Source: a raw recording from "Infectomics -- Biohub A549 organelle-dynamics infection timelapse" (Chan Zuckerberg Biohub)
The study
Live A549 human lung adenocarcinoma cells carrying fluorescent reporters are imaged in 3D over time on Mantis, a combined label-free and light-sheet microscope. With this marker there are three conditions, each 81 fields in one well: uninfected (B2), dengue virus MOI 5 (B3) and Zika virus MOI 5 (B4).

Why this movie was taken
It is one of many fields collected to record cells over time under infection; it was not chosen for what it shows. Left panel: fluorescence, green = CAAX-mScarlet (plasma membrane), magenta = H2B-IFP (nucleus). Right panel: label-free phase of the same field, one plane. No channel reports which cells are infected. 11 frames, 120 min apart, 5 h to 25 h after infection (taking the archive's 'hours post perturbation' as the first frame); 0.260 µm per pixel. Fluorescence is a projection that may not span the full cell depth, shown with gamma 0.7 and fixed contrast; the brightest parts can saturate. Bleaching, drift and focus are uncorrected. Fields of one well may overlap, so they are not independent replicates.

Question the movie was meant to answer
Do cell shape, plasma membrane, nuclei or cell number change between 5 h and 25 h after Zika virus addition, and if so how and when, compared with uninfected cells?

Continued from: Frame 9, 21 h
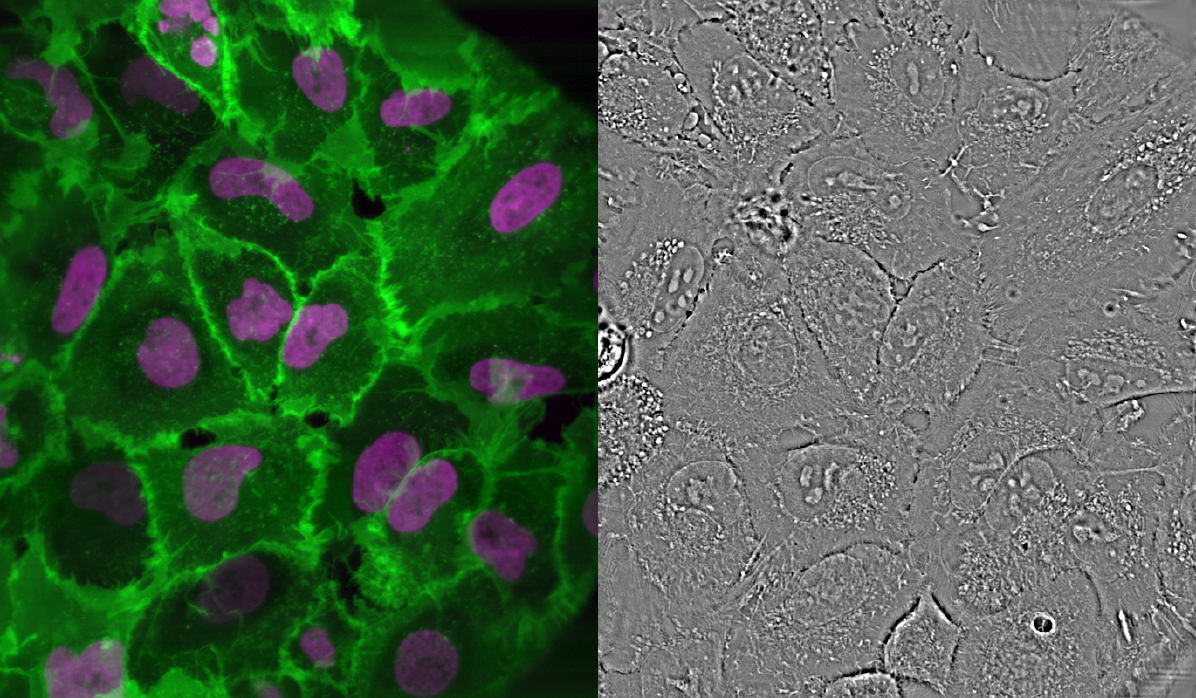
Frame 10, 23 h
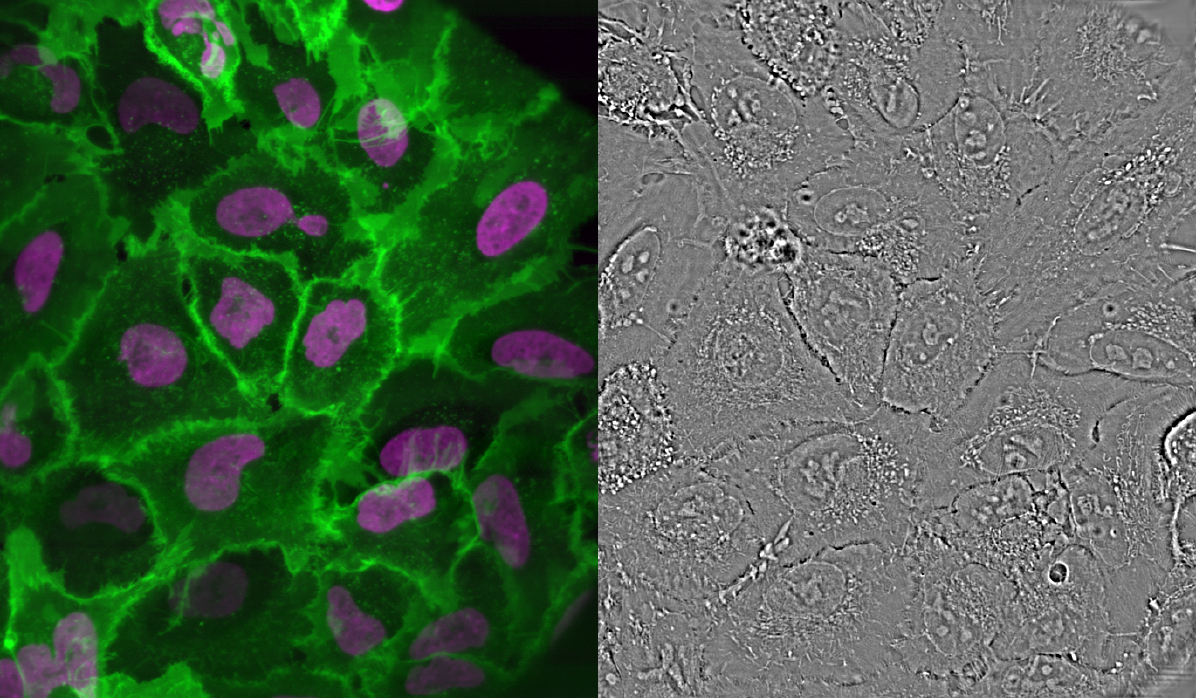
The bent-nucleus cell has changed its nucleus without visibly dividing: the curved body is now a smooth oval with a small H2B lobe on a thin neck. The lobe holds only about a sixth of the total H2B, which is otherwise nearly unchanged, so this is no ordinary division. Chromatin has probably been drawn into a narrow part of the nucleus as the cell moved, though a pre-existing lobe turning into view is possible. The cell's margins now seal the gap on its right, while the residual phase clump persists, so clearance is incomplete.

The central daughters have spread further, and both nuclei remain scalloped. The star-shaped newborn has probably respread around a larger, longer nucleus. Beside it, the coarse round nucleus has given way to two parallel nuclei split by CAAX membrane and carrying roughly its H2B, so that cell has most likely divided.

At the top, the cell with fragmented H2B has more crumpled but no brighter pieces and dense phase granules, favouring a damaged nucleus. The dim nucleus below it stays crescent-shaped around a rounded, granule-ringed patch of cytoplasm; a viral replication compartment or an ordinary organelle cluster could lie there. The left-edge granular cell persists, and a refractile rounded cell appears at the right edge.

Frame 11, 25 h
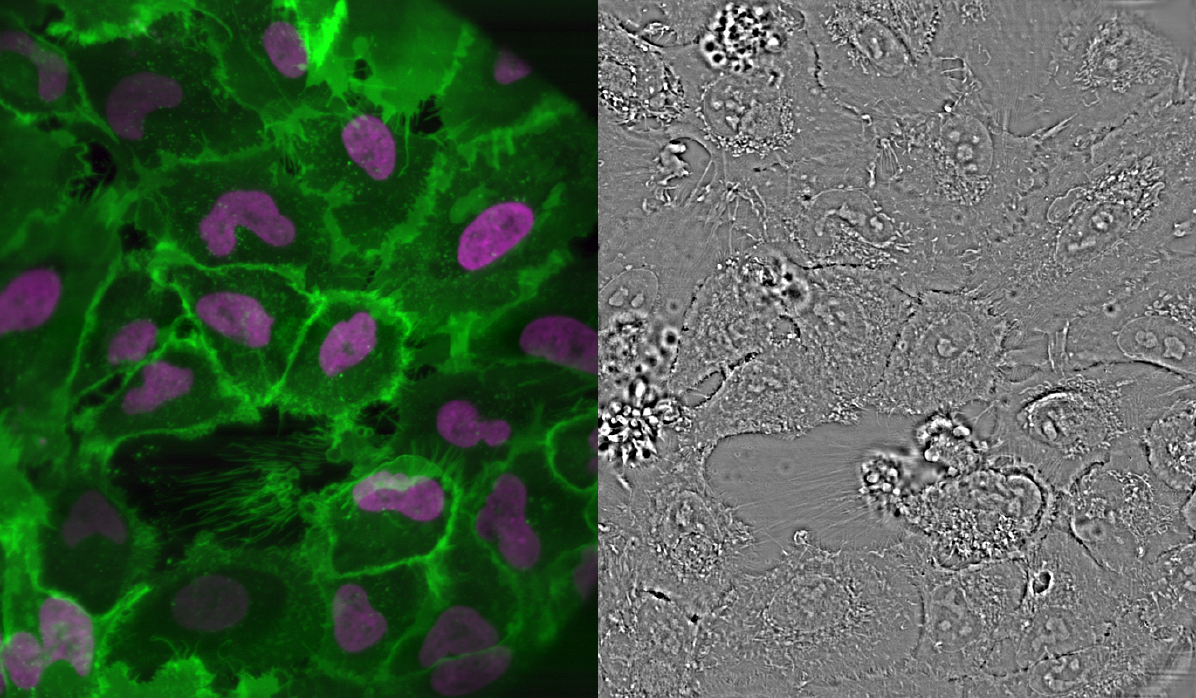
Death has become more frequent by 25 h, while other cells still move and divide. The cell with the comma-shaped nucleus below the central daughters has pulled away from its broad contacts, leaving a bare gap crossed by CAAX-marked retraction fibres. They lead to blebbed, refractile clumps with CAAX-ringed vesicles and no clear H2B nucleus, so it most likely contracted and died, probably by apoptosis, although H2B could have risen beyond the projected depth. The top cell with fragmented H2B and the left-edge granular cell have also given way to blebbed clumps without clear nuclei, probably dead too.

Left of the central daughters, two smaller nuclei separated by CAAX membrane replace one round nucleus and together hold about 90% of its H2B, a probable division. The bent-nucleus cell's necked lobe is gone and its nucleus is now a horseshoe. Several other nuclei are also deeply indented, far more than at 5-11 h. In other work, the Zika viroplasm is mature in most infected cells by 24 h and bends the neighbouring nucleus into a bean shape (PMC8699624).

Three uninfected fields show no comparable large clump in full view and no rise in indented nuclei, so both changes fit Zika injury; no marker shows which cells here are infected.

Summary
A549 cells form a motile epithelial sheet, crawling and spreading while they break and remake contacts. From 5 to 13 h they largely closed the openings in the sheet (from about 8% to 2% of the field), and later rearrangements opened new ones. Division continued throughout. At 11 h, two nuclei replaced one at the left edge, probably a division. The central cell divided between 17 and 19 h, sharing its H2B between two daughters. A probable newborn pair lay at the lower edge at 21 h, and further probable divisions followed at 23 and 25 h. The upper-right cell narrowed at 13 h but respread by 15 h, so contraction could reverse.

Damage was patchy and late. One of the two brightest-H2B cells contracted at 17 h and probably died by 19 h; neighbours covered the adjacent gap by 21-23 h. Its former partner probably became the cell with fragmented H2B at 21 h, and was a blebbed clump by 25 h. A granule-packed cell and the comma-nucleus cell were lost too, the latter leaving a large gap with CAAX-marked fibres. Most visible cells remained spread, with intact nuclei.

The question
Yes, with limits. Migration changed shape and contacts in both infected and uninfected fields, and some small, retracted cells were newborn daughters. Two late changes stood out. Large blebbed clumps appeared from 17-19 h in this and two other Zika fields, whereas three uninfected fields showed none fully in view, only a partial patch at one edge and small beads. Indented or lobed nuclei rose here from 3 of 52 isolated nuclear outlines at 5-11 h to 21 of 64 at 19-25 h; across three fields per condition they went from 13 of 134 to 59 of 170 with Zika, but from 33 of 134 to 13 of 157 without. These counts revisit the same cells, include some touching nuclei, and come from one well each. Visible nuclei rose from 16 to about 25, and counts rose in uninfected fields too, so cell number shows no clear Zika effect. The pattern fits viral injury, but with no infection marker no single death or nucleus can be assigned to Zika.

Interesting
1. The central cell's nucleus stayed lobed while it moved, and its daughters were irregular too. A weak lamina or unbalanced chromosomes could transmit this shape. I am confident of the lobes, unsure of inheritance. Lineage tracking with lamin imaging and karyotyping could test it.

2. Several nuclei curve into kidney, crescent or horseshoe shapes late in the movie, at least one around a rounded, granule-ringed patch of cytoplasm. In other work, Zika gathers the ER into a compact viroplasm in 79% of infected cells by 24 h, beside a bean-shaped nucleus (PMC8699624), and its replication vesicles cluster on one side of the nucleus in about 80% of infected A549 cells at 24 h (PMC13288479). A viral cause is therefore plausible, but crowding bends nuclei too, and one nucleus changed shape within 2 h. Blinded scoring with staining for viral dsRNA and ER could test it.

3. The 25 h gap holds a fan of membrane fibres, probably left by abrupt contraction. They might retain vesicles or virus. I am fairly confident of retraction, but have no evidence for viral cargo. Faster imaging, adhesion markers and viral envelope staining would test both.

